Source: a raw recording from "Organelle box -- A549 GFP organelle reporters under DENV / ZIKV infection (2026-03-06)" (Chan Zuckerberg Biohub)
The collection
Live A549 human lung adenocarcinoma cells, each well carrying one GFP-tagged organelle marker, were imaged in 3D every 6 hours on a spinning-disk confocal in two uninfected wells, a Dengue-virus well and a Zika-virus well. The archive gives no virus dose and says only that filming began a few hours after virus was added to the infected wells.

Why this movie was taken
It is one field of an uninfected control, well B1, for comparison with infected wells; it was not chosen for any event. Left: GFP-tagged MAP4, a microtubule marker, as a maximum projection that may not span the whole cell depth, shown with gamma 0.7; the brightest parts can saturate. Right: label-free phase of the same field, reconstructed from brightfield, one plane. Scale 0.353 µm per pixel. There are only 4 frames, at 0, 6, 12 and 18 h after the first, so cells can move, divide or detach unseen between them. Bleaching, drift and focus are uncorrected. Fields of one well may overlap and are not independent replicates.

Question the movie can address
What do the MAP4 signal, cell shape and cell number do over 18 h in cells given no virus?

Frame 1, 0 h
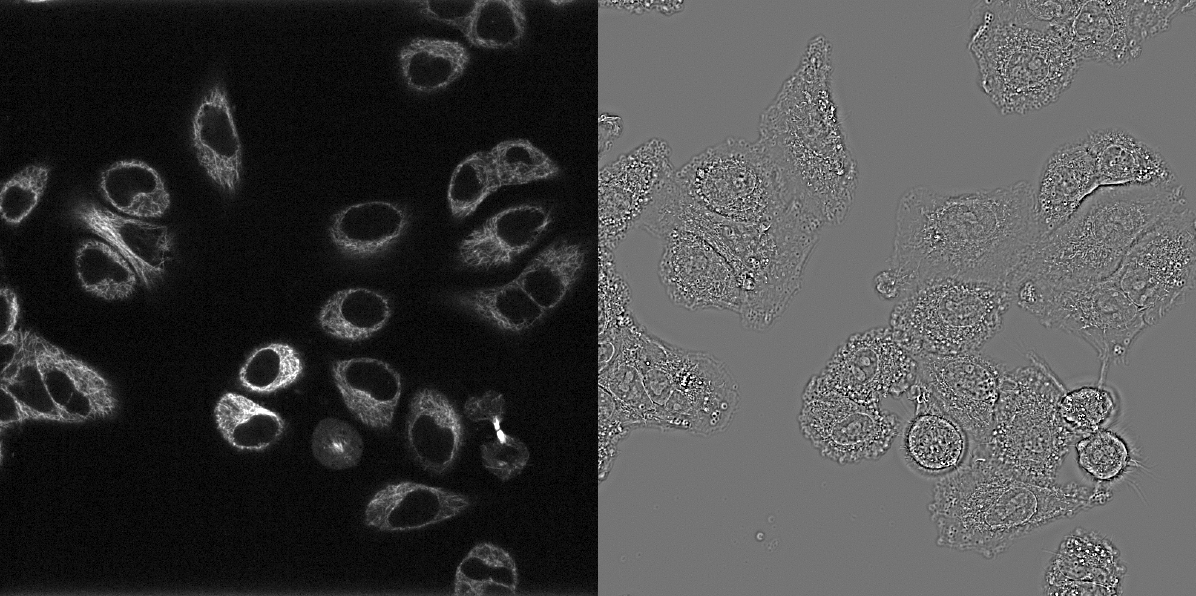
These A549 lung carcinoma cells carry GFP on MAP4, a protein that binds along the sides of microtubules and, in other work, stabilises them and favours regrowth after shrinkage. The signal therefore reports mostly polymerised microtubules, the tracks for organelle transport and, in division, the material of the spindle. With no virus in this well, the movie asks how this network, cell shape and cell number change through ordinary growth, as a baseline for dengue and Zika wells.

The culture now looks healthy and is dividing. Most cells are in interphase, spread in loose islands with open space left to grow into, and MAP4 filaments form a mesh around nuclei that exclude it. In several cells the mesh is densest beside an indented nucleus, probably where the centrosome organises microtubules. Phase shows lamellae reaching well beyond the MAP4 signal, so the projection probably misses the thin cell margins. Brightness differs between cells, which may reflect expression level as much as microtubule density.

Two rounded daughters are finishing cytokinesis, joined by an intense MAP4 bridge of bundled microtubules. A third rounded cell has hazy MAP4 around a short central streak, probably a mitotic spindle, its interphase mesh dismantled.

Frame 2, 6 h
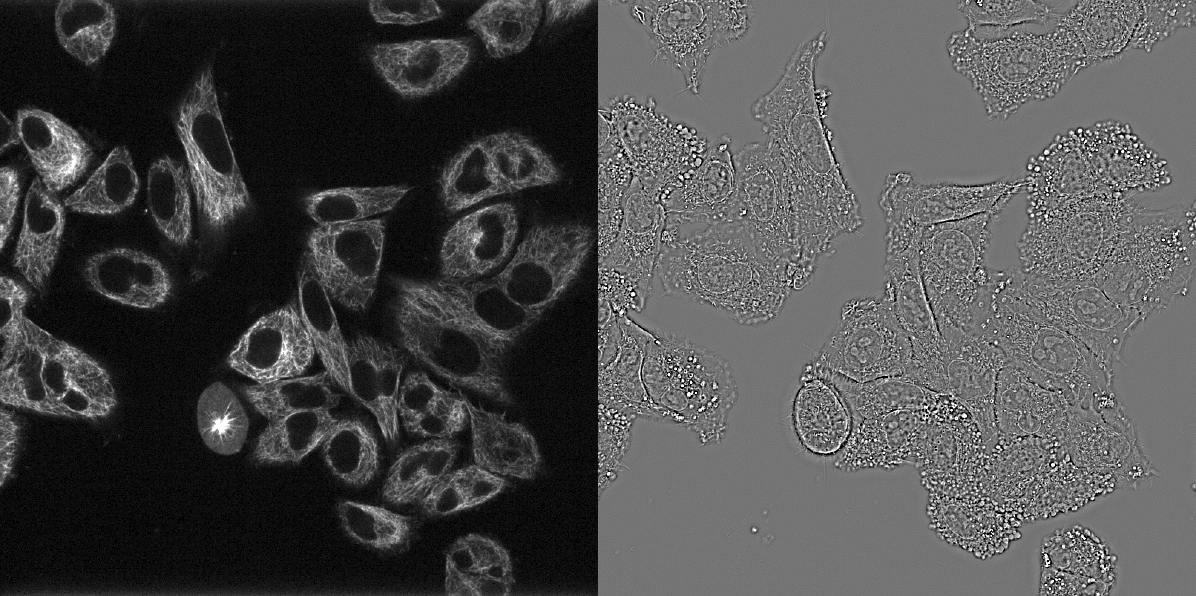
The culture keeps proliferating. Roughly a third more cells now occupy the field, about 38 against 28, and they cover some 58% of it instead of 49%. About half of the gain lies in the central and right-hand islands, where division can supply it. The rest sits along the left and upper borders, where cells such as one at the upper left edge have probably moved in. The earlier rounded daughters and the probable mitotic cell are no longer recognisable as such. Flattened cells with filamentous MAP4 fill that area, so these cells have probably re-spread and rebuilt interphase arrays, but six hours is too long to trace lineages.

A new cell has entered mitosis at the island's edge, probably one of the bright pair seen earlier. It is rounded in phase, with an intense MAP4 aster in a hazy cytoplasm: microtubules radiate from one focus, as in a prometaphase spindle seen obliquely or a monopolar one. The haze fits mesh disassembly and mitotic phosphorylation, known to weaken MAP4 binding [PMC7479186].

Interphase meshes now look much broader, but probably mainly because the focal plane has changed, so this is weak evidence of remodelling. Granules are also more conspicuous, with about one and a half times as many per cell area, despite the absence of virus; their identity is unclear and sharper focus may contribute.

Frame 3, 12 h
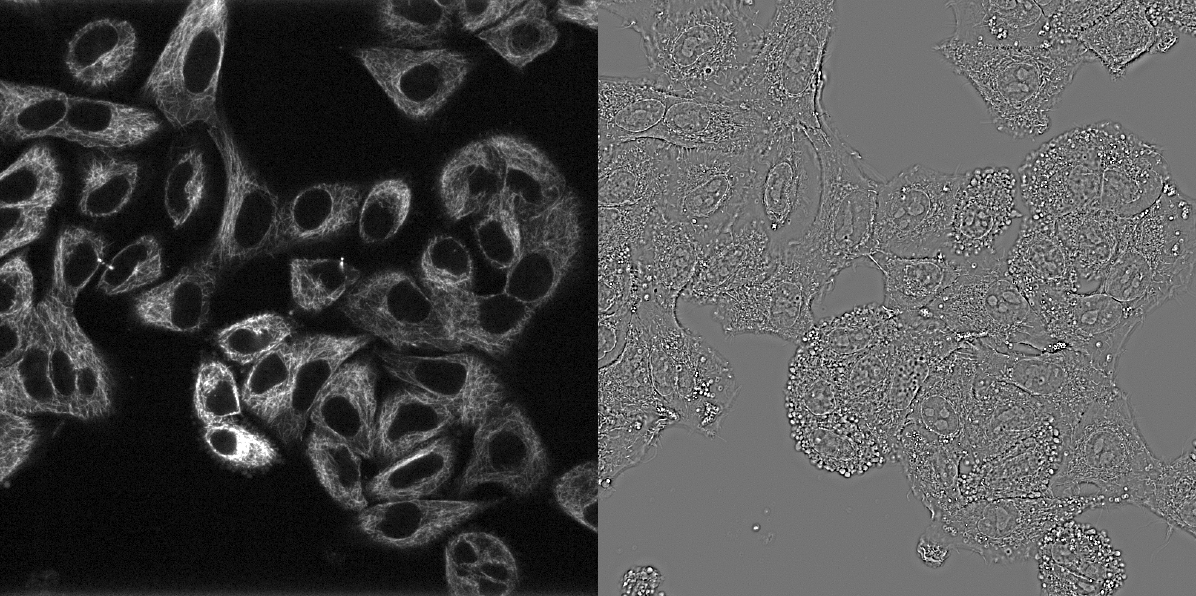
The culture is still dividing, and cells are closing the space between islands, now covering nearly 70% of the field. Where the mitotic cell stood at 6 h, two bright, adjoining interphase cells now sit at the island edge. They are probably its daughters, which favours a prometaphase spindle over a lasting monopolar arrest; a third bright cell beside them is probably the other member of the earlier bright pair. Their strong MAP4 may reflect compact, thick cytoplasm as much as denser microtubules.

In the left group, two cells are in late cytokinesis: paired MAP4 spots flank a dim gap between them, as expected for a midbody, whose dense central overlap often excludes label. Both cells have already flattened and rebuilt interphase meshes, so microtubule recovery comes before final separation here. A second pair of intense MAP4 spots projects from the edge of a central cell that already has a nucleus and a MAP4 focus beside it. It is probably another late bridge or a midbody remnant, though its partner is not resolved. No cell is now clearly in mitosis.

Phase shows the left sheet meeting the central island through spread cells, one with a long parallel microtubule bundle along its axis, probably from stretching or migration. Cell number has risen by about a fifth, by division and probably some entry from outside. Granules persist, so they belong to the uninfected baseline.

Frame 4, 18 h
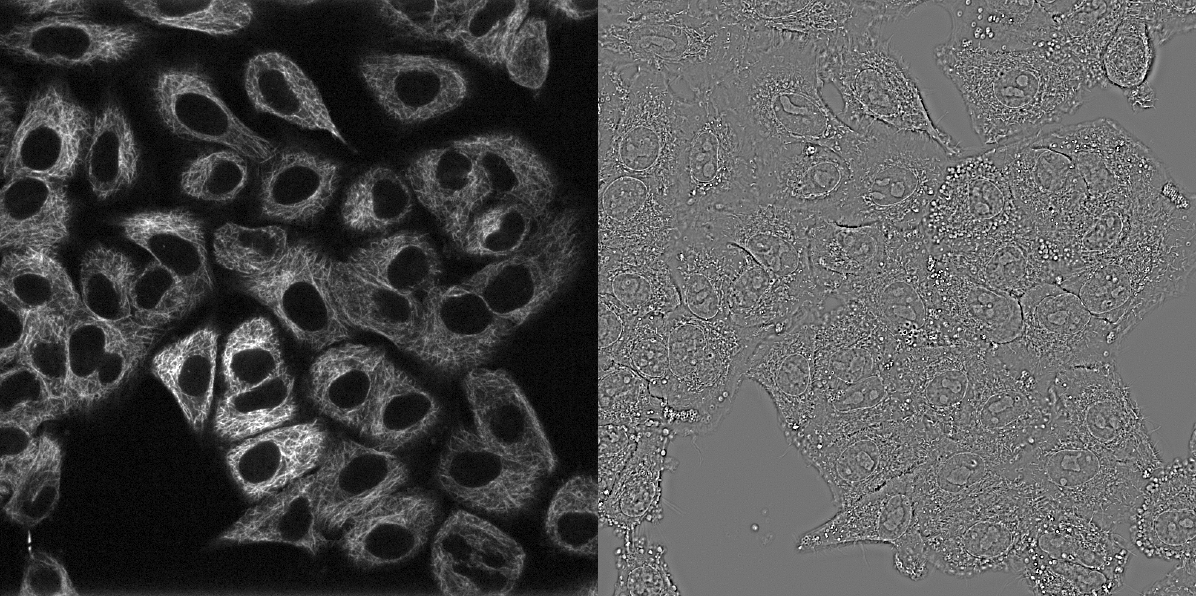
The cells now form a nearly continuous sheet and are still completing divisions. In phase, cells cover over 80% of the field and the left and central groups meet along a broad front, leaving one large bay below and smaller gaps toward the upper and right borders. Cell number again rises modestly, to about 50, from division and possibly entry. Cover has risen more than number since 12 h, so spreading of individual cells helps to close the space.

The strong MAP4 cells at the island edge have flattened, and their formerly near-saturated signal resolves into separate filaments. This supports compact, thick cytoplasm as part of their earlier brightness, though they remain brighter than neighbours, probably through higher expression. Two nuclei lie within one apparent outline there: either closely apposed daughters or a binucleate cell.

The earlier midbody in the left group is gone, so abscission has probably finished; the paired spots at the central cell are gone too. A new intense MAP4 bridge links two cells at the lower left that have already rebuilt interphase meshes, again fitting late cytokinesis. No spindle is clear. One cell at the upper right margin has drawn into a compact, sharply rimmed shape but keeps a fine MAP4 mesh, so it may be retracting or entering mitosis.

Granules stand out less, at about half their 6 h density across the cell area and least along the spread island edge, so their prominence probably depends partly on cell thickness. Over 18 h, this uninfected field shows growth, spreading and repeated microtubule rebuilding, without obvious network collapse.

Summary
Uninfected A549 cells dismantle and rebuild their microtubules as they grow and divide. In interphase, GFP-MAP4 marks a filament mesh around the nucleus. In mitosis, this gives way to a spindle in hazy cytoplasm, and a bridge of bundled microtubules later links the daughters.

At 0 h, loose islands included one pair in cytokinesis and a probable mitotic cell. By 6 h, flattened cells with interphase meshes filled that area, and another cell had rounded around an intense MAP4 aster. At 12 h, two adjoining bright cells, probably its daughters, stood at the same island edge; another, already spread pair retained a midbody-like junction, and a central cell carried a second set of paired MAP4 spots. By 18 h, the bright cells or their neighbours had flattened, both earlier midbody-like structures were gone, and a new bridge linked a pair at the lower left. Division and probable entry from outside had turned the islands into a nearly continuous sheet with one large gap and smaller ones near the borders.

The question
The movie answers it partly. MAP4 stays filamentous in almost all interphase cells at all four times, with clear mitotic reorganisation at 0 and 6 h and bridges or midbodies at 0, 12 and 18 h. Cell number rises from about 28 to 38, 46 and 50, roughly three-quarters in all, with the largest step between 0 and 6 h. Cells cover about 49, 58, 69 and 83% of the field. Covered area per cell does not rise overall, so the sheet fills mainly through added cells, with spreading helping most after 12 h. Six-hour gaps prevent a division rate or firm lineages, and migration across the borders inflates or hides growth; about half of the first gain lies near the left and upper borders. The MAP4 mesh also looks much broader after 0 h, but background specks change focus in the same step and another uninfected well broadens similarly, so this is probably mostly focus. MAP4 brightness cannot be read as microtubule amount, because expression, thickness, focus and saturation all contribute. One field gives no well-level average.

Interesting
1. Some cells have multiple or lobed nuclear gaps in MAP4, including a lower-right cell at several times and a bright cell with two nuclei at 18 h. This could mean failed cytokinesis or abnormal segregation, common in cancer lines. Confidence is moderate for unusual nuclei and low for cause; overlap or vacuoles could mimic them. DNA and membrane labels with 5-minute imaging would test this.

2. Strong MAP4 recurs at the central island edge: two bright cells at 0 h, three at 12 h, and about four bright nuclei at 18 h. Daughters may inherit high expression, perhaps with altered microtubule stability. Confidence is low to moderate without tracking. Lineage tracking, total-tubulin staining and nocodazole resistance could separate these.

3. Phase granules are prominent in some cells, especially at 6 and 12 h, and fall to about half their 6 h density by 18 h. Two other uninfected fields also show a decline after 6 h, but only the one from the same well shows the earlier rise. They may be lipid droplets, vesicles or surface blebs responding to crowding or shape. Confidence is moderate for the later decline, low for the early rise, where focus also changed, and low for identity. Lipid, lysosome and membrane dyes across focal planes would test it.

